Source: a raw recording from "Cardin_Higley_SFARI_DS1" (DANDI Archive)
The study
MeCP2 regulates gene expression; its loss causes Rett syndrome and its excess MECP2 duplication syndrome. The collection was made to compare large-scale neocortical activity in awake, head-fixed control, MeCP2 knock-down and MeCP2 overexpression mice.

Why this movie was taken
It is one recording of many, not chosen for its content: male mouse 11, CRISPR MeCP2 knock-down. Dorsal neocortex, both hemispheres from above, possibly rotated or mirrored. GCaMP brightens with pooled neural activity; each pixel pools many cells. The authors corrected for blood flow. Left: fluorescence, fixed contrast. Right: dF/F against each pixel's clip mean, black -3.7% to white +3.2%, smoothed; mid-grey is near no change. Midline and rear-vein changes are likely residual blood signal; mottling is noise. 200 frames, 0 to 59.7 s of the clip, about 0.3 s apart, each averaging 3 raw frames; every 4th image line used, then interpolated. No motion or bleaching correction was added. Spatial scale not recorded. No stimulus listed. Wheel speed (2 s means): running to about 38 s with slower bins at 10-12, 20-22 and 30-32 s; 0 from 38 to 44 s; 2 cm/s at 44-46 s; then running, slower at 48-50 and 54-56 s. Face movement was 16-31 on its 0-100 scale.

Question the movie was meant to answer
How does activity vary across the dorsal cortex over time, and does it relate to running or face movement?

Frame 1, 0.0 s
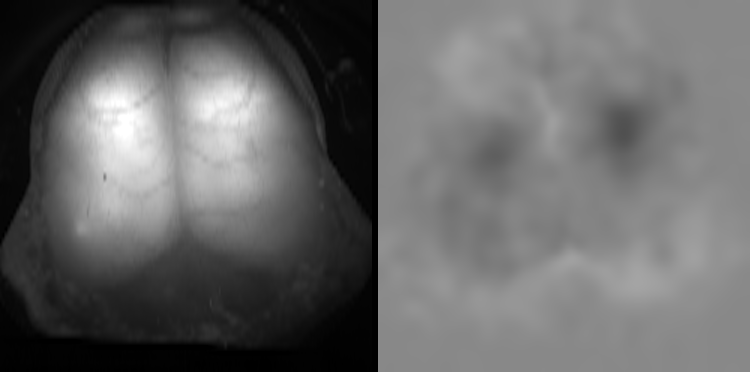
The dorsal neocortex of an awake, head-fixed mouse is seen from above, its two hemispheres separated by the midline and crossed by surface vessels. The narrow end is probably frontal, because the hemispheres diverge around the large rear veins at the other end. Motor, somatosensory, visual and association areas share this sheet. They are coupled by thalamic input, corticocortical and callosal axons, and arousal-linked cholinergic and noradrenergic input. When neurons fire, calcium enters and GCaMP brightens, so each pixel pools spiking and synaptic activity from many cell bodies and processes. Resting brightness, highest in the frontal half, also depends on indicator expression and illumination, so it does not rank areas by activity.

MeCP2 binds methylated DNA and tunes neuronal gene expression; its knock-down could alter excitation, inhibition and state-dependent coupling. This one animal can show how its cortex varies with running and face movement, but not what the knock-down changed.

The mouse is running, yet activity is not uniformly raised. A patch in each hemisphere, probably limb somatosensory or adjoining motor cortex, sits roughly 1–1.5% below its clip mean, more deeply on one side. Most other cortex is near its mean. The paired dips suggest loosely coordinated bilateral activity, perhaps a lull between bursts. The bright midline and rear-vein traces are probably residual blood signal.

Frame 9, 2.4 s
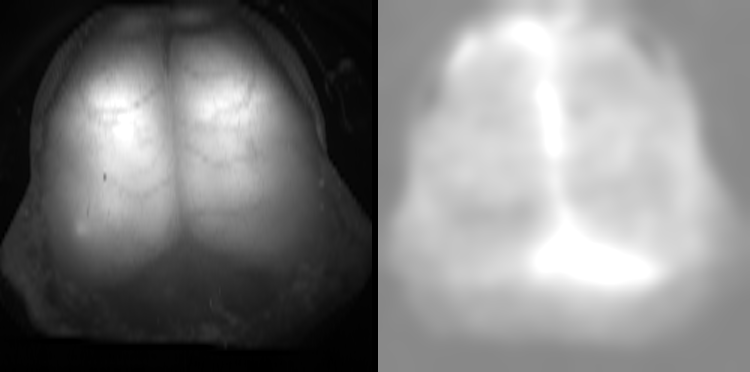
The limb somatosensory or motor patches leave their lull within a second, supporting the earlier reading of a pause between bursts. Their dips have largely faded by 0.3 s. By 0.9 s most cortex is about 1–1.5% above its mean, and the patch that had dipped deepest reaches roughly 2–2.5%, with a weaker rise opposite. This local excess fades by 1.5 s, while a broad elevation remains. Recurrent excitation and limb-related thalamic input could produce the brief peak, and arousal input during running the broader rise, but neither is shown.

The jump at 2.4 s is different. Nearly the whole sheet rises to about 2% between neighbouring frames, along with tissue behind the cortex, just as the rear veins swing from below their mean to saturation. Residual blood-volume change or brain movement probably contributes heavily, so this is weak evidence for a cortex-wide burst. Running continues throughout, so these fast changes do not simply follow its presence.

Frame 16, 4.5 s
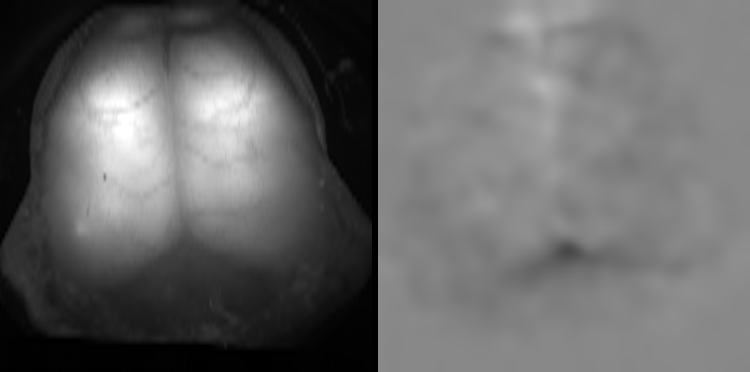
The cortex settles from a shared elevation to near its mean while the mouse keeps running. The 2.4 s surge does not simply decay. By 3.0 s the frontal cortex slips to or below its mean and the midline falls well below it while the rear vein stays bright, and by 3.3 s the midline is bright again. These swings strengthen the case for brain movement or residual blood signal up to 3.3 s, when the vein is still saturated.

The elevation at 3.6 s is more credibly neural. Both hemispheres sit roughly 1.5% above their mean once the rear vein has fallen close to its own, although the tissue behind them is still about 0.6% up. A rear patch in one hemisphere, probably visual cortex, leads its counterpart from 3.3 to 3.9 s, starting near 2.5%. The sheet then fades almost evenly, most steeply in the last 0.3 s, and reaches about its mean by 4.5 s. Shared arousal or thalamic input that wanes could do this, with the fall smoothed by calcium clearance and GCaMP unbinding, though a global blood-related component remains possible. Sustained running evidently does not hold the cortex at a fixed level.

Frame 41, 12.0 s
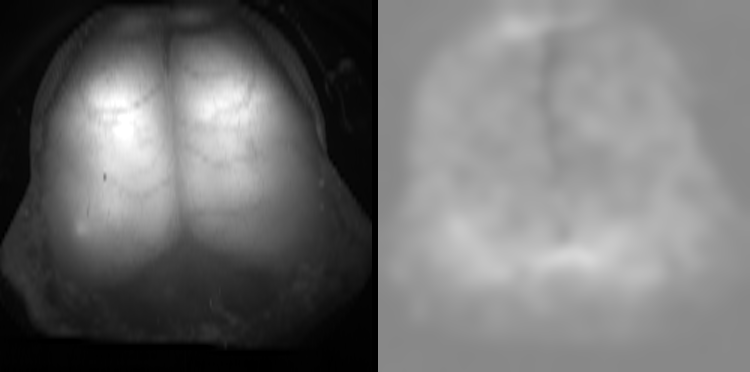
The cortex again shows a paired, area-specific lull, then shifts to a broad elevation weighted toward its rear. From 10.8 s the limb somatosensory or motor patches sink, reaching about 1.8% below their mean in both hemispheres at 11.1 s and remaining near 1.4% below at 11.4 s, while the rest of the sheet averages no more than about 0.5% below. They repeat the 0.0 s pattern, deeper and more evenly on the two sides. The rear vein turns from weakly bright to dark while they stay low, so a local drop in spiking and synaptic drive is plausible. This lull falls within a slower-running bin, so reduced limb-related input could contribute, but the first did not, and two dips cannot establish a link.

By 11.7 s these patches have recovered and rear cortex, probably visual, reaches about 1.3–1.5% on both sides, a level it largely keeps at 12.0 s. The nearby vein is still dark at 11.7 s, so spread from a bright vein does not explain the rise; shared thalamic or arousal input could drive it.

The earlier swings are less secure: the 5.7 s rise accompanies vein saturation, and the 9.6 s fall accompanies a dark vein and darker tissue behind the cortex. At 6.9 s frontal cortex modestly exceeds one rear territory, hinting at regional differences.

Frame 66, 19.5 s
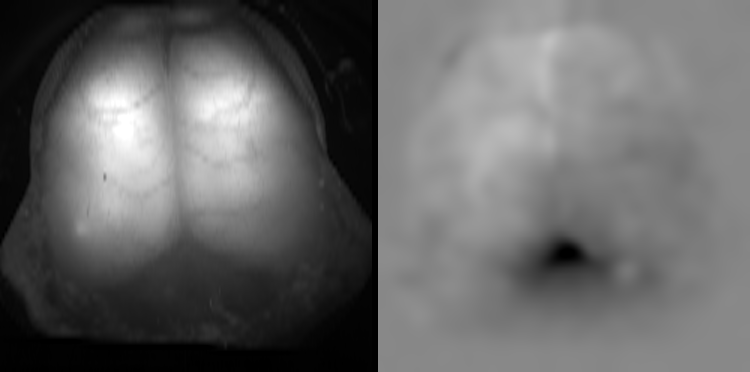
The limb somatosensory or adjoining motor cortex now shows the opposite of its earlier lulls: focal activations that shift between hemispheres while the mouse keeps running. From 12.9 to 13.5 s most of the sheet is about 1.5% above its mean, one limb patch reaches about 3%, and its counterpart about 2%. At 12.9 s the rear vein and the tissue behind the cortex are near their means, so synchronous spiking and synaptic input are plausible, although the bright midline suggests some blood signal. By 14.4 s the excess is gone.

The rear vein saturates from 15.0 to 16.8 s, so the broad rise at 15.3 s is insecure, yet the same limb patch alone stands near 2% at 16.2–16.5 s. The 14–16 s wheel bin is slow (9 cm/s), but the limb areas do not fall into a lull.

At 18.3 s that patch is near 1.9% and its counterpart near 0.8%, while frontal-lateral cortex sits near its mean. This contrast favours local circuits over a global gain change; limb feedback or motor drive, coupled across the callosum, could recruit them. By 19.2 s the lead has switched, with the opposite patch near 2% and the first near 0.8%, so callosal coupling does not lock the two sides. At 19.5 s about 1% remains on the newly leading side only.

The rear vein is dark at 19.5 s, so neighbouring rear-cortex changes are probably vascular.

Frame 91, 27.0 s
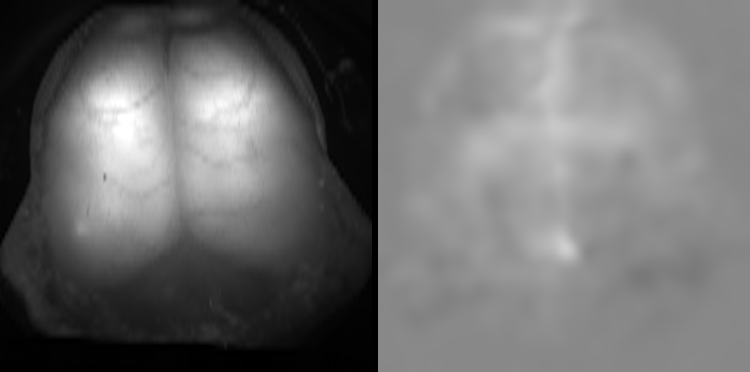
The limb somatosensory or adjoining motor cortex drops into its deepest lull of those described so far, then recovers into a paired activation. The sheet first falls nearly uniformly to about 1.5% below its mean at 20.1 s, but the rear vein is at the floor and the tissue behind darkens too, so this step is insecure. By 20.7 s it has partly recovered. From 21.6 to 22.8 s the paired limb patches then stand out at roughly 2–2.6% below, while the rest averages no more than about 0.8% below. They darken while the rear vein brightens, so simple spread of the vein signal is unlikely.

Like the 10.8–11.4 s dip, this lull begins in a slower-running bin. That makes reduced limb feedback or motor drive more plausible, but the lull lasts about 1.5 s and continues into the next bin, when the mouse averages 14 cm/s, and the 0.0 s dip remains an exception.

The patches shed most of the lull within 0.3 s, at 23.1 s, and most cortex is near its mean by 23.4 s. At 25.8 s it is broadly raised about 1%, with the limb patches at 1.5–2%; at 26.1 s one reaches 2.3% against 1.1% opposite, on the side that was weaker at 18.3 s, so neither side always leads. By 27.0 s the general rise has faded, leaving weaker limb activity, probably as recurrent and callosal drive wanes. The bright midline there is probably vascular.

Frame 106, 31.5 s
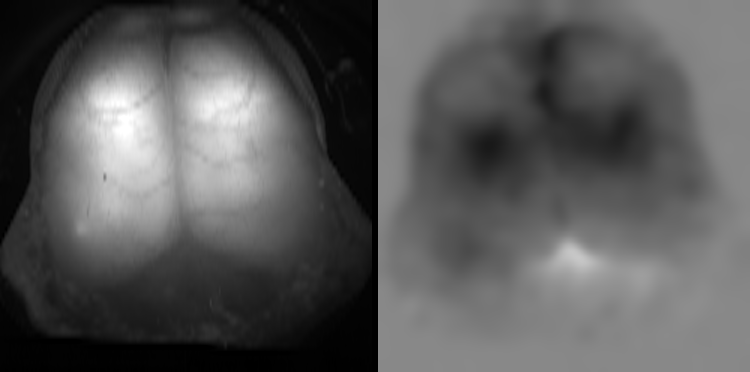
The limb somatosensory or adjoining motor cortex falls into a new paired lull, deeper than the one at 21.6–22.8 s. Most of the sheet is near its mean at 30.6 s. At 30.9 s one limb patch is still about 0.9% up while the other has begun to fall, so the two sides enter the lull slightly out of step. By 31.5 s the sheet sits about 1–1.5% below, with both limb patches near 2.5–3% below. In one hemisphere the trough is compact, while in the other it reaches toward the midline. Such a paired, area-specific loss probably reflects reduced spiking and synaptic drive, added to a shared fall in thalamic or arousal input.

This lull again falls in a slower-running bin, so the three slowest bins so far, at 3–6 cm/s, each contain one, although the 9 cm/s bin at 14–16 s did not. That strengthens the case for reduced limb feedback or motor drive during marked slowing, while the 0.0 s dip still lacks this match. The dark frontal midline suggests that blood signal deepens the broad fall.

Before this, cortical changes are modest: a frontal-weighted rise at 27.6 s, a rear fall at 28.5 s and a broad rise at 30.0 s all accompany strong vessel signals, making them insecure evidence of neural activity.

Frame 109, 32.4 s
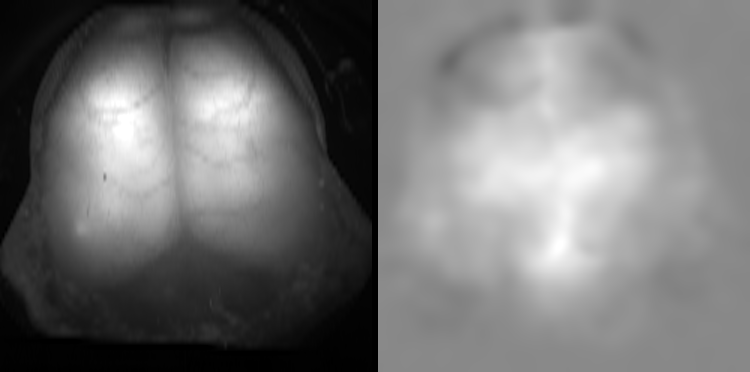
The limb somatosensory or adjoining motor cortex reaches the bottom of its lull, then rebounds into a strong paired activation within about 0.6 s. At 31.8 s both patches lie about 3% or more below their mean. The rear vein's brightness has faded by then, so the lull does not depend on that signal and reduced local spiking and synaptic drive gain support.

By 32.1 s rear cortex is within about 0.5% of its mean, while frontal and limb areas still lag about 1–1.5% below. At 32.4 s the limb patches and the medial cortex joining them reach about 2–2.5%, far above frontal-lateral cortex, which only returns to its mean. Renewed limb feedback or motor drive, amplified by recurrent and callosal excitation, could recruit them. The turn coincides roughly with the end of the slower-running bin, though 2 s averages cannot show which leads. The midline and rear vein brighten together and the frontal edges darken, so blood signal or movement probably inflates the medial part.

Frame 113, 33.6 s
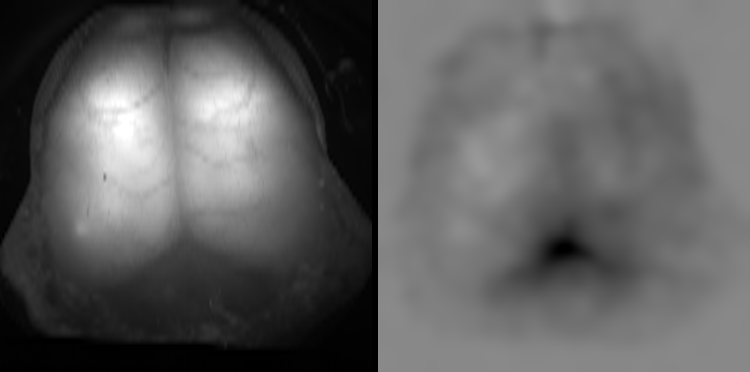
The limb somatosensory or adjoining motor cortex completes its rebound, then shuts off within a second, one hemisphere before the other, while the mouse keeps running. At 32.7 s the paired patches and the medial cortex between them average about 3% or reach the 3.2% ceiling, with the rest of the sheet about 1–1.5% up. The rear vein no longer stands out from the cortex, so the paired peak gains support as a burst of spiking and synaptic drive, although the saturated frontal midline probably still inflates its medial part. A swing from about −3% to +3% in about 0.9 s suggests release from a suppressed or weakly driven state, perhaps helped by renewed limb input.

By 33.0 s both patches have fallen to roughly 1.5%. At 33.3 s one still holds near 1.4% while the other is almost at its mean, and by 33.6 s the first has also faded and its counterpart is about 1% below. Waning drive and local inhibition could end the burst on each side separately; a purely global change would not stagger them. The rear vein is black from 33.0 s, so blood signal or movement probably adds to the shared part of the fall. The near-mean state arrives during running, so resumed locomotion triggers no sustained activation here.

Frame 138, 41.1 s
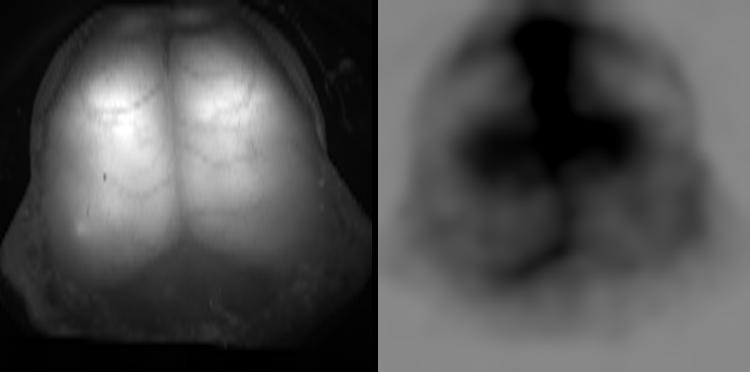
The limb somatosensory or adjoining motor cortex enters its longest lull so far as the mouse stops running, the strongest link yet between these areas and locomotion. The sheet is about 1% up at 36.0 s. At 37.2 s frontal cortex and the midline fall first, but this front-weighted drop accompanies a small brain shift and is insecure. The limb patches then sink to 2–3% below their mean by 37.8 s and stay about 3–3.6% below through 41.1 s, whereas earlier lulls lasted 1.5 s or less. The fall begins in a wheel bin that still averages 11 cm/s, so 2 s means cannot show whether running or limb activity ended first. Loss of limb feedback and motor drive probably quiets these circuits; in other mice, primary somatosensory areas show the largest activation during steady walking [PMC10120783]. Face movement also drops, to 16, and the shallower fall of about 1.5% elsewhere fits waning cholinergic and noradrenergic arousal, which in other mice follows facial movement better than walking speed [PMC10238096], though neither input is measured here.

At 38.4 s the dark midline narrows while the patches remain about 3% below, and the rear vein later darkens without deepening them much, so vessels do not explain the lull. The wide midline at 41.1 s probably exaggerates the medial loss joining the patches.

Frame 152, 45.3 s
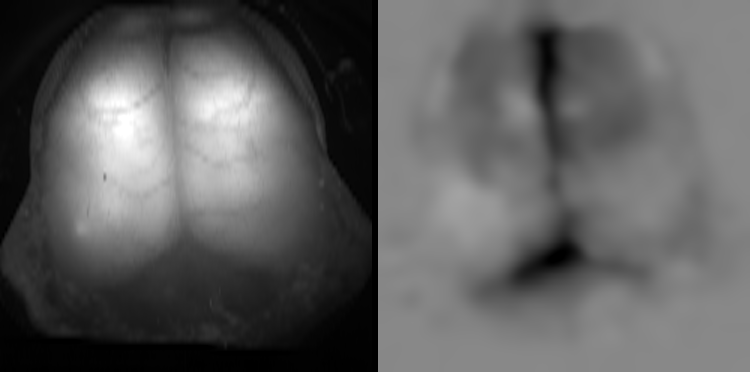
The limb somatosensory or adjoining motor cortex stays suppressed while the mouse stands still, partly recovers on the way, and lightens sharply as the wheel begins to turn. The patches hold near 3.5% below their mean at 41.4 s, then rise to about 2% below by 42.0 s with the wheel at zero, while the rest of the sheet lightens from about 1.5% to 0.7% below. No running accompanies this step, so it points to arousal, posture or small movements the wheel does not register; the dark midline narrows at the same time, so part of it may be blood signal. From 42.0 to 44.1 s the patches stay roughly 1.7–2.6% below, about 1.2% lower than other cortex. This persistence, unlike the brief lulls during running, supports a sustained loss of limb feedback and motor drive, with a weaker shared fall in arousal input.

The patches deepen to about 3% below at 44.7 s, but the whole sheet, midline and rear vein darken together, so blood signal or movement probably contributes. By 45.3 s they are about 1–1.5% below, and one rear territory, probably visual, is slightly above its mean. Renewed movement or arousal could drive this recovery, although 2 s wheel averages cannot show which came first. No limb burst has appeared yet.

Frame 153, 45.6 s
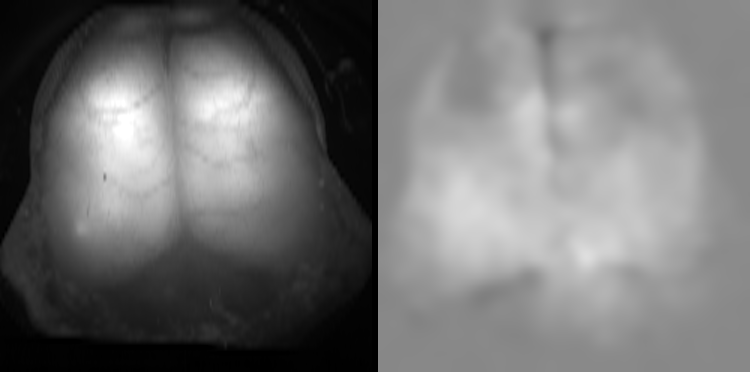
The dorsal cortex moves from partial recovery to broad activation as the mouse begins walking again. Within 0.3 s most of both hemispheres rises to about 1-1.5% above the mean. The rear lateral territory that led at 45.3 s, probably visual, reaches about 2% and stays ahead of its counterpart. Renewed arousal input could lift the whole sheet, and self-generated visual flow or locomotor modulation could favour visual circuits, though none of these is measured.

Two small areas beside the midline, probably medial motor or hindlimb cortex, reach nearly 2%, while frontal-lateral cortex only returns to near its mean. Both areas already stood out from their darker surroundings at 45.3 s, so local spiking and synaptic drive are plausible.

The size of the jump is less secure: the rear vein and midline lose most of their darkness together, and tissue behind the cortex brightens, so blood signal or movement probably adds to it. The bright spot near the vein junction is especially suspect.

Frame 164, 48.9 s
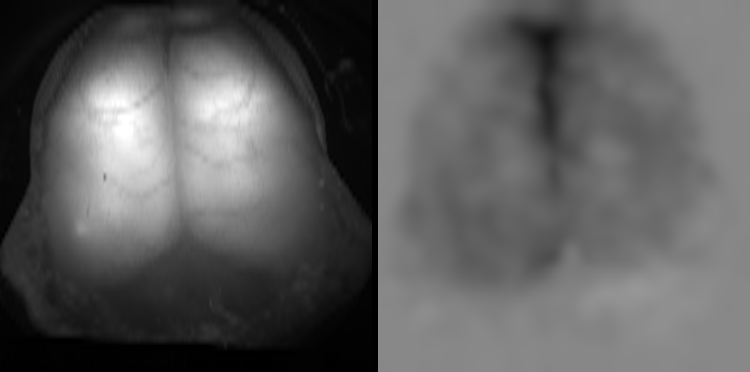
The limb somatosensory or adjoining motor cortex switches back on twice as walking becomes running, then loses its excess as the whole sheet falls. At 45.9–46.2 s both limb patches reach about 2%, with the rest of both hemispheres near 1–1.2%, so limb circuits join the broad activation within about 0.6 s of its start. This fades to near or slightly above the mean by 46.8 s.

A second paired limb activation appears at 47.4 s and stands out more clearly at 47.7 s, at roughly 2%. The rear vein drops from saturation to slightly dark while these patches persist, so local spiking and synaptic drive are plausible. By 48.0 s the patches are down to about 0.6%. Renewed limb feedback and motor drive could recruit them, giving short-lived bursts rather than a sustained level.

By 48.9 s most cortex lies about 1% below its mean, in another slower-running bin. The limb patches are not selectively depressed, which so far weakens the link between slowing and limb lulls. Waning arousal could lower the sheet, but the dark frontal midline suggests that blood signal or movement contributes.

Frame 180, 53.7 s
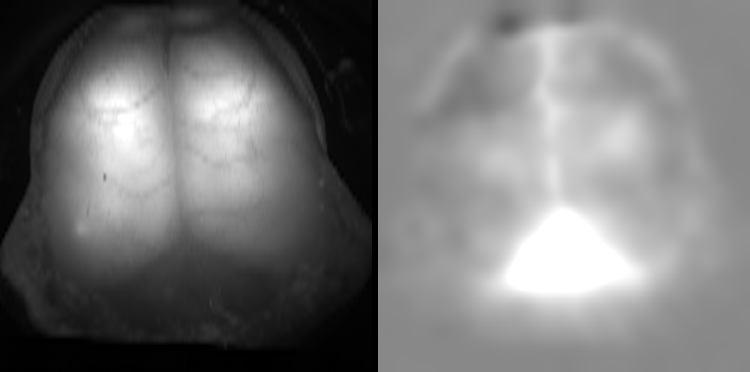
The limb somatosensory or adjoining motor cortex is activated twice, each time for under a second, while the strongest change in the field is probably vascular. At 49.8 s a compact patch in one hemisphere nears 1% above its mean while frontal cortex is about 1% below, a front-to-rear contrast that brain movement may exaggerate. At 50.1 s both limb areas rise to about 1.1% and 1.6%, and a weak elevation remains at 50.4 s. This first rise straddles the end of a slower-running bin and peaks as a 19 cm/s bin begins, so it fits renewed limb drive and does not count against a link with slowing. By 51.3 s most cortex is slightly below its mean although running continues.

At 53.7 s the paired limb patches reach about 1.3–2%, stronger on the same side as before, probably through limb feedback or motor drive coupled across the callosum. The rear vein swings from dark to broadly saturated by 52.2 s and the midline brightens, so blood signal or movement may inflate this rise. However, the rear-cortex brightening beside the vein recedes between 52.8 and 53.7 s as the separate limb patches strengthen, supporting a local neural contribution.

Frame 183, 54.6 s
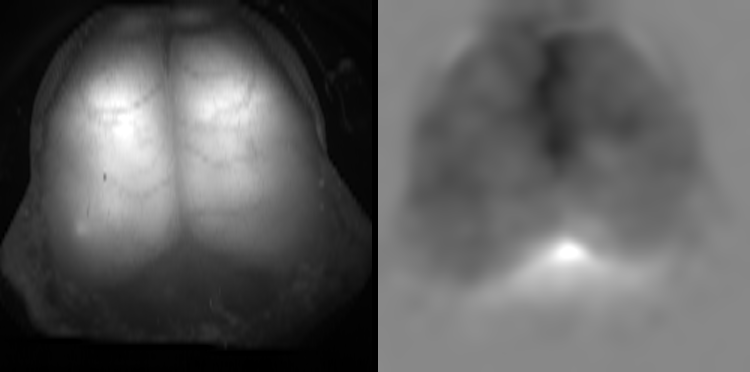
The limb somatosensory or adjoining motor cortex loses its paired activation over about 0.6 s, then the whole sheet drops as the mouse enters another slower-running bin. The patches fade from about 1.3-2% at 53.7 s to roughly 0.5% or less by 54.3 s, as limb drive and recurrent excitation probably wane and GCaMP releases calcium. On the stronger side, the remaining excess lies further back and toward the midline. Activity may pass to a neighbouring limb area, or the first focus may simply decay sooner.

Between 54.3 and 54.6 s both hemispheres fall to about 1-1.5% below their mean. Reduced arousal input could contribute, but the frontal midline darkens abruptly to about 2.5% below and the rear vein's brightness shrinks, so blood signal or movement probably adds much of this step. The limb patches, at about 1.2% and 1.6% below, are barely lower than their surroundings, so this is still a broad fall. It may be the start of a limb lull, but the frames do not yet separate the two.

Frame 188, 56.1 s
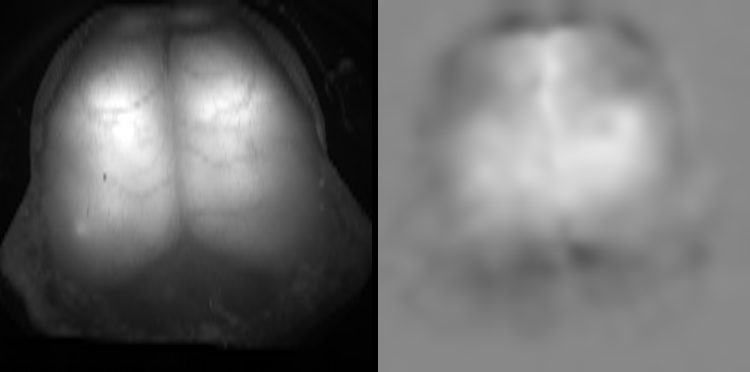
The limb somatosensory or adjoining motor cortex falls into another deep paired lull, then rebounds into an activation centred on limb and medial-posterior cortex. The patches drop selectively by 54.9 s and bottom out at 55.2 s, reaching the −3.7% floor in one hemisphere and about −3.4% in the other, while the rest of the sheet averages about 2% below. They outlast the dark frontal midline, which has largely merged with its surroundings by 55.5 s, so reduced local spiking and synaptic drive are likely. Leaving aside the stop, four of the six bins slower than 10 cm/s now contain a limb lull; those at 14–16 and 48–50 s do not. Face movement was brisk in both (31 and 28) and low in three of the four with lulls (17–21), so the lulls may follow reduced overall engagement as well as slower stepping.

By 55.8 s most cortex is within about 1% of its mean, rear areas slightly ahead of frontal-lateral ones. At 56.1 s limb and medial-posterior cortex reach about 1.5–2.2% while the rest only returns to its mean, and the core of the deepest trough lags its surroundings, perhaps recovering later from suppression. Renewed limb drive and recurrent excitation could power this rebound, which resembles that at 32.4 s. The rear vein is no longer bright, but the bright frontal midline probably adds blood signal or movement medially.

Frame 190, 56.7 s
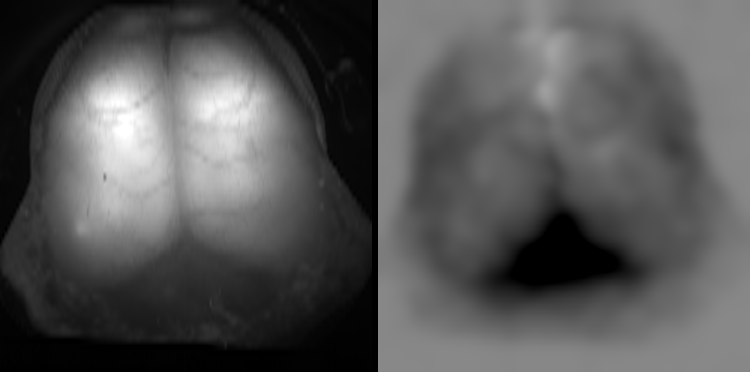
The limb somatosensory or adjoining motor cortex ends its rebound within about 0.6 s, and the whole sheet falls below its mean although this wheel bin is back to running. At 56.4 s the limb patch in the hemisphere with the deepest trough still reaches about 1.5%, with a weaker rise opposite. The trough's core no longer clearly lags its surroundings, so it probably just recovered slightly later. By 56.7 s most cortex lies about 1–1.5% down, the limb patches slightly less so than lateral cortex. As after the 32.7 s peak, waning drive and inhibition could end the burst, leaving no sustained activation as running resumes.

The size of the fall is insecure. The rear vein drops from slightly dark to the floor by 56.4 s and its dark area then widens, while the frontal midline stays bright, so blood signal or brain movement probably deepens the broad drop, especially in rear cortex beside the vein.

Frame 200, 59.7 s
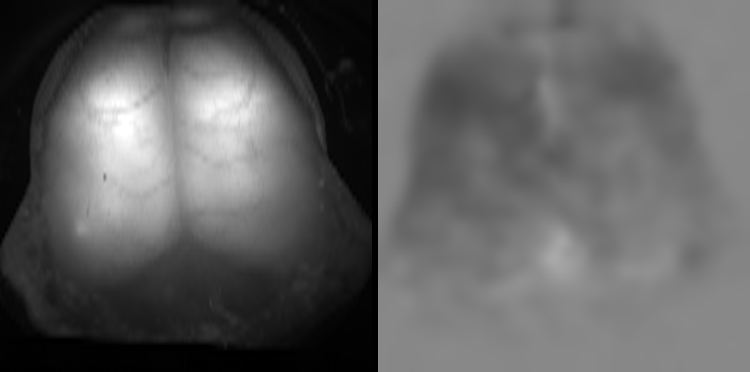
The limb somatosensory or adjoining motor cortex falls into another deep paired lull, this time in a running bin, then returns to its mean without a visible rebound burst. The 56.7 s fall was therefore the start of a larger decline: by 57.3 s most cortex is about 2-3% down. At 57.6 s one limb patch reaches the floor and its counterpart lies about 3% or more below. The patches deepen as the rear vein's dark area shrinks, supporting reduced local spiking and synaptic drive, although tissue behind the cortex is 1–2% down as well, so the near-uniform fall probably includes blood signal or movement.

Most cortex is near its mean by 58.2 s, while the rear vein stays dark. At 59.7 s frontal-lateral cortex dips about 1-1.5% on both sides, and the rest of one hemisphere is almost as low, leaving the opposite rear cortex relatively higher.

Like the 0.0 s dip, this lull shows that slowing is not required. Face movement is also ordinary then (25), so neither measure predicts it. Limb circuits probably alternate between engaged and quiet states, with locomotion and overall engagement biasing them; the prolonged suppression at the stop remains the clearest link.

